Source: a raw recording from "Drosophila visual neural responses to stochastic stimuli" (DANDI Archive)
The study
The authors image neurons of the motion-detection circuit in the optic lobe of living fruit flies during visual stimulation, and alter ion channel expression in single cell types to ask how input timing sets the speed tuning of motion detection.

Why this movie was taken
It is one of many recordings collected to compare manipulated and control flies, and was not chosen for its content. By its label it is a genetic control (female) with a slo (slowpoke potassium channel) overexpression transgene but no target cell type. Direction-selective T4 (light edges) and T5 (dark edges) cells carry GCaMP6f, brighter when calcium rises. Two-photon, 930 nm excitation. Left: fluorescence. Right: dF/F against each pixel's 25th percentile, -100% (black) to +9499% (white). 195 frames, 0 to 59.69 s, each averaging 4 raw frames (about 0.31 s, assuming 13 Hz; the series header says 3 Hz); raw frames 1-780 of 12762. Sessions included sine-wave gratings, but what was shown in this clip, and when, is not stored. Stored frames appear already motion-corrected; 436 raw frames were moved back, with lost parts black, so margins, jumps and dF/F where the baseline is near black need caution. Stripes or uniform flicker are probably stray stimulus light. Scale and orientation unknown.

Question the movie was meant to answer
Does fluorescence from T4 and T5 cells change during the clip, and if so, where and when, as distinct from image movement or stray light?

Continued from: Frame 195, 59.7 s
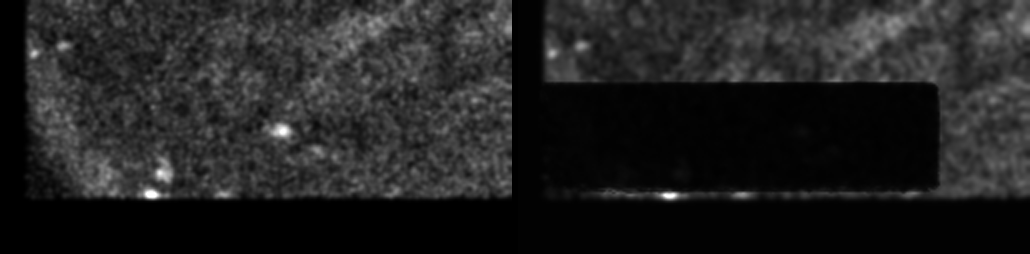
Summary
T4 and T5 cells compare differently timed inputs from neighbouring points in the eye. From other work, preferred motion raises calcium in their terminals, which form layered visual maps in the lobula plate (PMC5047565). Slowpoke can alter neuronal timing, but this control has no target cell type, so the circuit should run normally.

Here the neurites are mostly quiet, interrupted by brief bouts. From 11.4 to 13.5 s, activity passes from a curved band at one margin to a cluster at the other. The same margin lights again at 23.7 s, followed by upper clusters at 24.9 s. From 33.2 s a curved band and its strands brighten, then groups light in sequence until 34.5 s. One neighbouring pair rises and falls between 36.3 and 38.2 s. At 45.8 to 46.5 s neighbouring groups again light in turn, and at 57.5 to 59 s two broad clusters do so with fine strands. Jumps near 12, 24.5, 30.5, 35 and 45 s change which tissue is visible, but landmarks allow early and late views to be matched. Over the later part, the central spot becomes brighter while the lower spot dims.

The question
Yes, fluorescence changes, and much of it is better explained by calcium than by movement or stray light. The strongest cases are the 13.2 to 14.5 s fade, the pair at 36.3 to 38.2 s and the 45.8 to 46.5 s sequence, because landmarks stay in place while only certain neurites change. Other flies of the study, several with steady tissue, are active at similar clip times: their average activity follows this fly's (correlation 0.61), and no other time offset matched as well. This suggests a shared stimulus programme.

Caution remains. Coverage is lost in the jumps, dF/F is inflated over near-black baselines, and a little stray light is likely, since the background beyond the tissue falls near 47 to 50 s. Because the stimulus is not stored, direction selectivity cannot be judged.

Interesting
First, neighbouring groups light in sequence, one way near 11 to 13 s and the opposite way near 34 and 46 s. In some other flies, sweeps run one way near 12 s and back near 34 or 46 s. Edges crossing the visual map in opposite directions would do this. Confidence is moderate; stimulus records aligned to the frames would test it.

Second, most large jumps occur during activity, and the first two follow its onset. Stimulus-evoked fly movement may shift the brain, or bright responding neurites may mislead the frame alignment. Confidence in either cause is low. An activity-insensitive red marker and filming of the legs would separate them.

Third, the central and lower spots diverge from 34.5 to 59.7 s while keeping the same arrangement. Neighbouring processes may hold different, slowly changing resting calcium. Confidence is low, since slow focal drift could do this; repeated volumes with a red marker would test it.

